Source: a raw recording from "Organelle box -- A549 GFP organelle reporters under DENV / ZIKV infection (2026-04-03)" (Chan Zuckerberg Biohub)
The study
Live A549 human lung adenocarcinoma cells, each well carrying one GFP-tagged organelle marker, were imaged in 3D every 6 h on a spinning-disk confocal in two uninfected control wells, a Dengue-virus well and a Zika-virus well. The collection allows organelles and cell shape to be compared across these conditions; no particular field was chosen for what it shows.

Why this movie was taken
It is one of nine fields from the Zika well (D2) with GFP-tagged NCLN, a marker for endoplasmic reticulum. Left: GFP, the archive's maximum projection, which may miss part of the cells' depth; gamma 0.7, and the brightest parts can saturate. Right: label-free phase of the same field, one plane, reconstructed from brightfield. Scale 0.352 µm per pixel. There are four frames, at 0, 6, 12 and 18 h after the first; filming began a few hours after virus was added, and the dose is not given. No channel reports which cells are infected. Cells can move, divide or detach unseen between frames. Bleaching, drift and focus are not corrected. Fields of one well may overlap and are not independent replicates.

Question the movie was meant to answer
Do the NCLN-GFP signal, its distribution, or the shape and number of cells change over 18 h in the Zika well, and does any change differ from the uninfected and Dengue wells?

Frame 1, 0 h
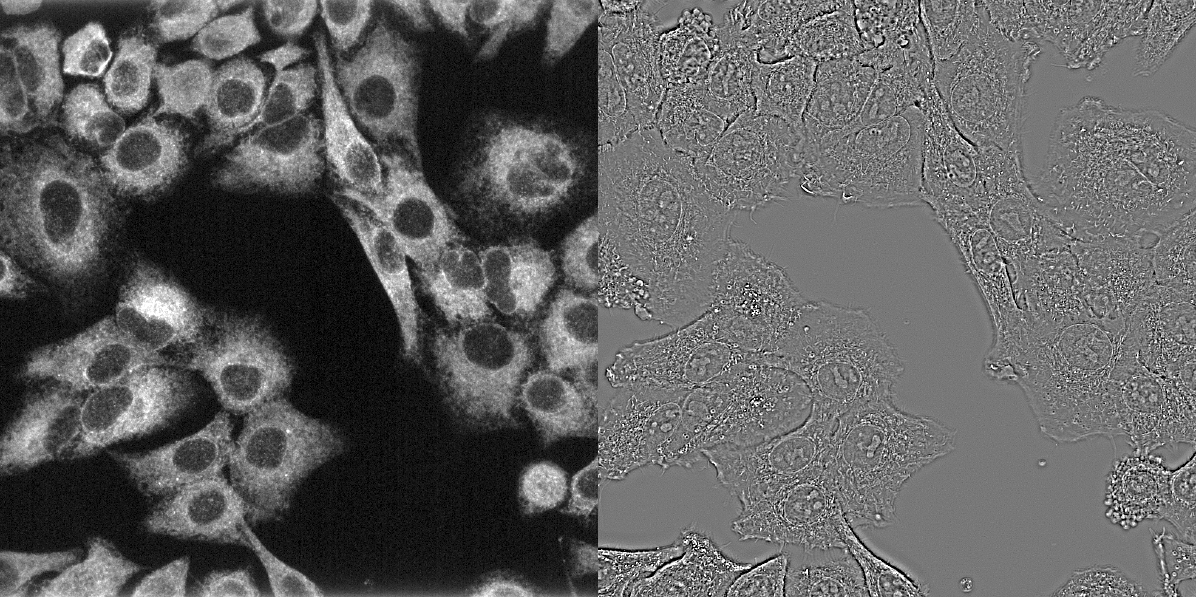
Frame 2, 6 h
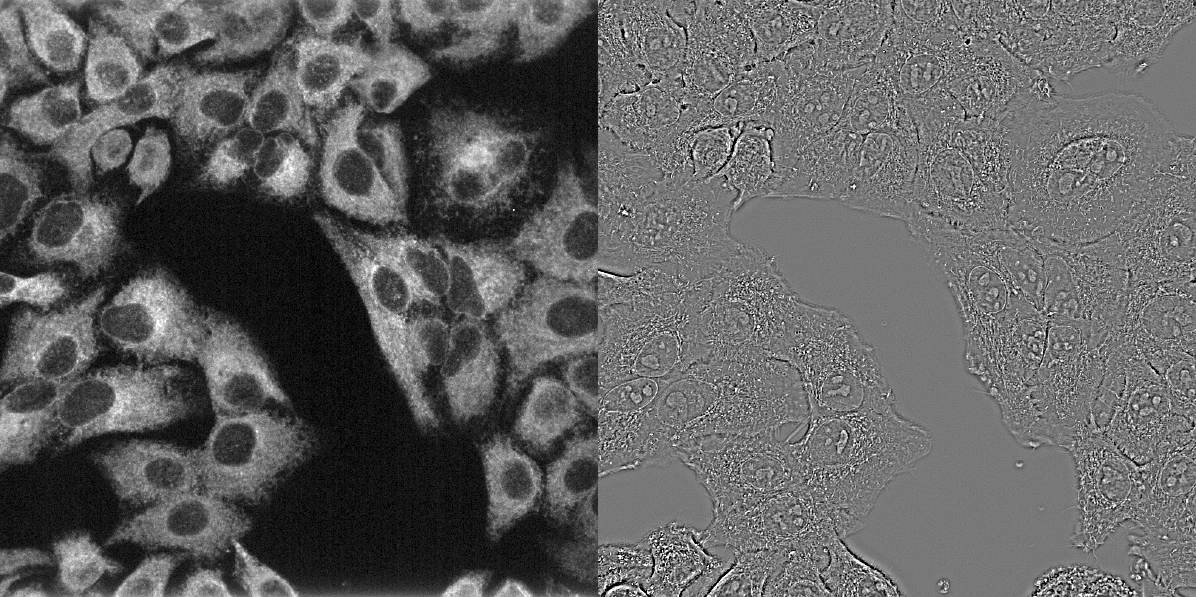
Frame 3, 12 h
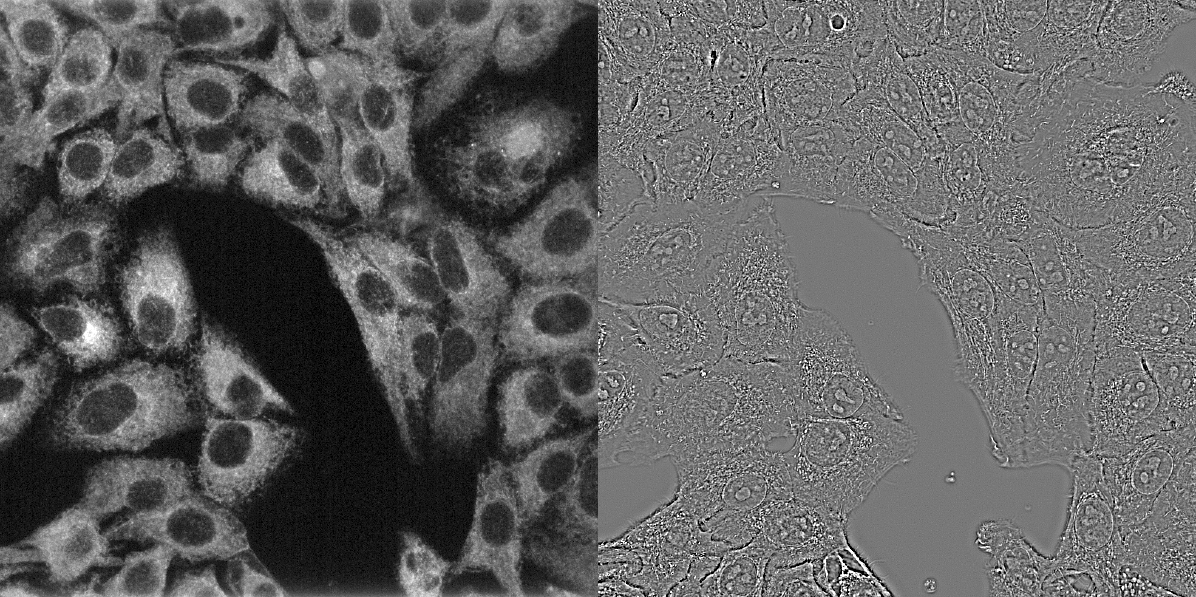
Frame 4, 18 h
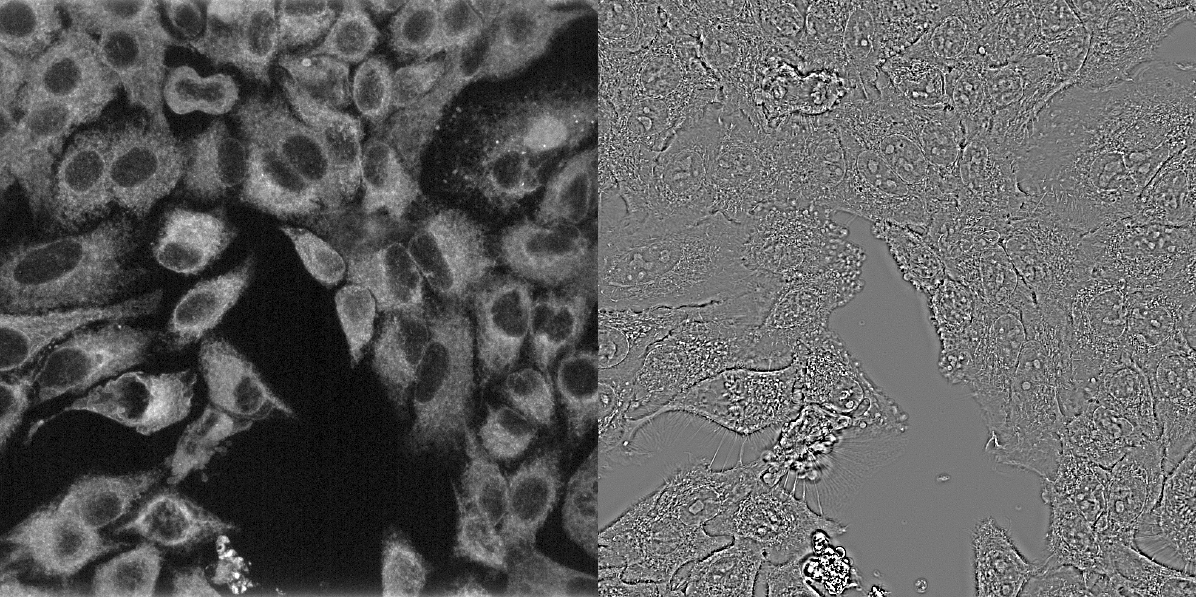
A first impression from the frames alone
A diffuse juxtanuclear ER patch condenses into a smooth rounded body that persists for at least 6 h. At 0 h the cell has bright but diffuse ER around its nuclear lobes. At 6 h NCLN concentrates between the lobes, and at 12 and 18 h it is a smooth rounded body beside them while the outer ER looks sparse. Several processes could do this: flaviviral gathering of replication membranes, stacked or whorled smooth ER, ER collected around clustered centrosomes in a polyploid cell, or an overlying or engulfed NCLN-bright fragment. NCLN belongs to a translocon linked to ribosomes, so its enrichment in the body would bear on whether this is rough, synthetic ER or ribosome-poor membrane. Infection is unmarked and the left panel is a maximum projection.

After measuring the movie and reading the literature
Membrane network gathers into ball beside nucleus
In one very large cell in the Zika well, a fuzzy patch of endoplasmic reticulum beside the nucleus becomes a smooth, sharp-edged ball by 12 to 18 hours, resembling a known effect of Zika and dengue viruses, although nothing in this movie shows that the cell is infected.

No channel shows infection, and dsRNA or NS3 staining, the z-stack and electron microscopy, which a viral reading needs, cannot be run here. The biology below is one tracked cell plus a count over six movies.

In a very large A549 cell with a lobed nucleus, the NCLN-marked endoplasmic reticulum starts as a bright diffuse area around the lobes, gathers between them by 6 h, and is a smooth rounded body beside them at 12 and 18 h. Circularity rises from 0.65 to 1.18 and edge sharpness from 4.1 to 7.1% of peak per pixel. The rest of the field keeps the same edge sharpness, so focus does not explain it, and at 12-18 h the body is smoother than 99-100% of other bright ER in the field. ER on the sides away from the body falls to about half or less, more than the 18% dimming of the field. Against a simple 'condensation', the body becomes neither brighter nor larger, its contrast to the surrounding ER stays at 2.8-3.0, and the patch was one-sided and fairly smooth from the start.

Smooth patches pressed into nuclei recur in the second Zika field and most clearly in the dengue field. Semi-blind scoring gave 16 strict calls in three virus-well movies (Zika 2 and 4, dengue 10) and 2 in three uninfected movies, roughly 2.6% and 0.4% of counted nuclei-frames. Among scored crops this is 16 of 54 against 2 of 26 (p = 0.043), but repeat frames of a cell are counted, and with looser calls it is 22 against 6 (p = 0.14). Ten of 16 come from one dengue field; Zika alone is 6 against 2. Loose automatic shape counts did not separate the wells, and the calls do not rise cleanly with time. The excess is suggestive only.

The best explanation, at about 60%, is the known flavivirus ER compartment. The nearest paper opened, PMC13288479, reports Zika replication vesicles and calnexin ER gathered on one side of the nucleus in A549. PMC8699624 describes toroidal or spherical viroplasms beside an indented nucleus, and PMC10754076 shows live convergence with sparser ER elsewhere. The strongest rival, about 25%, is ordinary one-sided ER in a polyploid cell that compacted as it turned; one uninfected cell has a nearly as round and sharp patch. The maximum projection could also make an overlying fragment, or thick ER seen end-on, look like a body; phase shows no closed outline, but has an arc at its upper edge.

What is left as new is small: the NCLN label in such a body. Whether this translocon protein is enriched, or merely follows membrane, is untested. The record has no paper.

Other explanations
1) Ordinary one-sided or centrosome-gathered ER in a polyploid cell, compacted by turning or thickening in projection: about 25%. For: the patch was one-sided at 0 h; contrast to surround never rose (2.9 to 2.8); uninfected lobed-nucleus cells have bright one-sided ER (un2_6 frame 2 at x503,y356; un1_4 frame 4 at x132,y155); un1_5 frame 3 (x75,y557) has a round, sharp patch (circularity 1.14, edge 6.9) close to the target's values, though grainier (0.098); loose automatic shape counts do not separate wells (ZIKV_0 5, ZIKV_3 4, DENV_2 11, uninfected 3, 7, 6). Against: smoothness beyond 99-100% of the field's ER at 12-18 h and loss of outer ER on the sides away from the body. 2) Overlying or engulfed NCLN-bright fragment or cell: about 8%. For: maximum projection; smooth disc; a phase arc along its upper edge at 6 and 12 h could be a boundary. Against: no closed outline in phase and a continuous position beside the nuclear lobes from 6 h. 3) Stress whorls or stacking (OSER) by the tagged membrane protein, or an aggresome without replication membranes: about 6%. 4) Focus, dimming or display: about 1%; focus control flat.

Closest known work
Nearest: PMC13288479 (opened passages): ZIKV and WNV replication vesicles cluster asymmetrically at the MTOC with calnexin ER in A549; same cell line and virus; differs in fixed immunofluorescence in the passages read, no NCLN, no single cell followed. PMC8699624 (opened): ZIKV condenses ER into a toroidal or spherical viroplasm beside a bean-shaped nucleus, 12-24 h, DENV-2 by 48 h; SNB19 cells, ER staining mostly fixed. PMC10754076 (opened): live super-resolution, ER clusters merge into perinuclear compartments with sparser ER elsewhere; HeLa, synthetic ER marker. PMC7708840 (opened): dense central ER matrix with dsRNA, NS2B and NS4B in ZIKV-infected U87 cells. PMC13517270 (opened): ZIKV NS3 alone makes a spherical ER-derived compartment. PMC7505659, PMC11169918, PMC9630114 (abstracts only): NCLN belongs to a ribosome-bound translocon; nothing on its place in flavivirus compartments in the abstracts seen. Left as new: only the NCLN label and the 6-hourly sequence in one unmarked A549 cell.

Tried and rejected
First blob detector fired on ordinary cytoplasm (1,339 hits) and was dropped. On the core-to-ring score the target itself missed the 1.5 cut in every frame (1.14, 1.42, 1.32, 1.24), so it is not among the strict calls and large cells are undercounted. Automatic shape counts depend on thresholds; only circularity of at least 1.0 tilts to virus wells at 18 h (ZIKV_0 1, ZIKV_3 3, DENV_2 5; uninfected 0, 0, 1), a cut chosen after seeing the target, and over all frames it gives ZIKV_0 4, ZIKV_3 4, DENV_2 8, uninfected 1, 2, 1. Only target frame 4 passed it. A second visual pass on those crops (9 virus-well, 1 uninfected) is not independent. Scoring was semi-blind since I had seen whole frames. Phase texture inside the body did not differ clearly in frames 1-3. Growing brighter or larger: rejected. Timing: the 16 calls are not confined to late frames (0, 6, 12, 18 h: 1, 5, 3, 7), so a clean rise with time is not shown. No further movies could be opened (limit reached).

